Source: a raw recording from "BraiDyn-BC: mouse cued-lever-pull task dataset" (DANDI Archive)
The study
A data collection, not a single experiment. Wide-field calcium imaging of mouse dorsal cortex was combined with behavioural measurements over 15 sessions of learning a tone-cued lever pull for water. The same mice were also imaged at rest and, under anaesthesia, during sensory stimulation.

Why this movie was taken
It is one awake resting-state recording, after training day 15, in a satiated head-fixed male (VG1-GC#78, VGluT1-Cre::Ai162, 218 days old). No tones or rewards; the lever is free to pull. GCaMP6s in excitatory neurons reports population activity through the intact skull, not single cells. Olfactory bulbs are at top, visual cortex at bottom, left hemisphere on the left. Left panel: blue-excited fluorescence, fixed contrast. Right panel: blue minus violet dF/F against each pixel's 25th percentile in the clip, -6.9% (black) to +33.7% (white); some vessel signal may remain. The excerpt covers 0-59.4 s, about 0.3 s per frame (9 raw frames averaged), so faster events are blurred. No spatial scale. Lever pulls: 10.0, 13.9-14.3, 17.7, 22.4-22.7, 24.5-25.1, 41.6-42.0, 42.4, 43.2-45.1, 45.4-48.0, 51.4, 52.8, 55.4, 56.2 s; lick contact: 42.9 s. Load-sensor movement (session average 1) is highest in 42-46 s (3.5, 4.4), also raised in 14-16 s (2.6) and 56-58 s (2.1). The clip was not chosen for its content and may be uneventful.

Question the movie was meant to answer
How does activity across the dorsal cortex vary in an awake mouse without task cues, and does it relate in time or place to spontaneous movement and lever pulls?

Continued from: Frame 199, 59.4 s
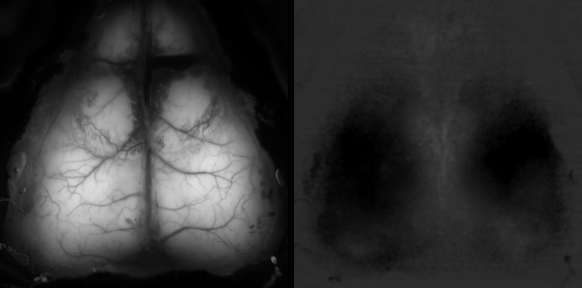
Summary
VGluT1-expressing excitatory neurons across the dorsal cortex report their pooled activity through GCaMP6s. In this mouse they moved through a few recurring, mostly bilateral states, each lasting from under a second to a few seconds. Shared callosal, thalamic and arousal-related drive probably sets these states.

Frontal bursts recruited frontal motor cortex with lateral (probably whisker or face) and usually retrosplenial cortex (1.2, 10.2, 15.3, 17.7, 21.6, 24.6, 27.6, 46.2, 52.8, 54.6, 56.1 s; weaker at 12.3 and 58.8 s). Most left the limb areas low, but those at 15.3, 46.2 and 56.1 s broke into a limb-centred state. Limb-centred states recruited probable limb somatosensory and parietal cortex (14.4, 25.2, 51.6, 55.5 s), most intensely at 42.9-45.6 s during vigorous movement, while anterolateral frontal cortex sank by 44.7 s. Frontal and lateral troughs followed several activations, often leaving visual cortex slightly raised, mainly on the right (26.1, 47.4, 53.7, 57.3 s). The olfactory bulbs rose and fell with body movement and posterior cortex rather than with frontal bursts. The clip ended in lateral and limb-area quiet at 59.4 s.

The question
The movie answers this partly. Without task cues, activity varied strongly, as changing regional patterns rather than one global rise and fall. Its clearest relation to behaviour is in limb and parietal cortex, whose activity followed load-sensor movement in 2 s bins (correlation about 0.94, and still about 0.8 without the vigorous 42-46 s); two other resting mice showed the same for the limb region. Limb activity faded by 46.5 s although the lever was still pulled, so it followed body movement better than lever position. Frontal motor cortex did not rise with movement. Pulls had no single signature: frontal bursts came within half a second of 5 of 13 pull onsets, no more than chance can explain here, while others met limb-centred states (13.9, 51.4 s) and similar bursts came without a pull (1.2, 27.6 s). One minute, few pulls, 0.3 s averaging and no face video prevent causal or lead-lag conclusions.

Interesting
1. Trough, anterolateral frontal flare, then frontal burst occurred at 26.4-27.6 and 53.7-54.6 s, and more loosely, with a second dip, at 57.3-58.8 s; after the 47.4 s trough the flare led to a broad activation instead. Low drive may prime a rebound, or repeated facial movements may impose the order. I am only moderately sure of the sequence and unsure of the cause. Full-rate event-triggered averages with face video, then brief optogenetic silencing of frontal cortex, would test it.

2. Limb-centred states with depressed frontal cortex ended in an abrupt frontal and lateral burst and then a frontal trough (15.3, 46.2, 56.1 s). This could be rebound after selective withdrawal of drive or inhibition, or a stereotyped end to a movement. I am fairly confident of the pattern from three cases, less of trough depth, given possible blood residue. Interneuron and thalamic-axon imaging, with improved haemodynamic correction, would test it.

3. The bulbs followed body movement in 2 s bins (correlation about 0.8, and 0.7-0.85 in two other resting mice) while staying near reference in some frontal bursts (17.7, 27.6 s). Bulb activity follows sniffing even without odour in other mice (PMC3610170), so sniffing that accompanies movement may link them; that is a guess. Nasal airflow recording, with odour delivery and brief nostril occlusion, would test it.

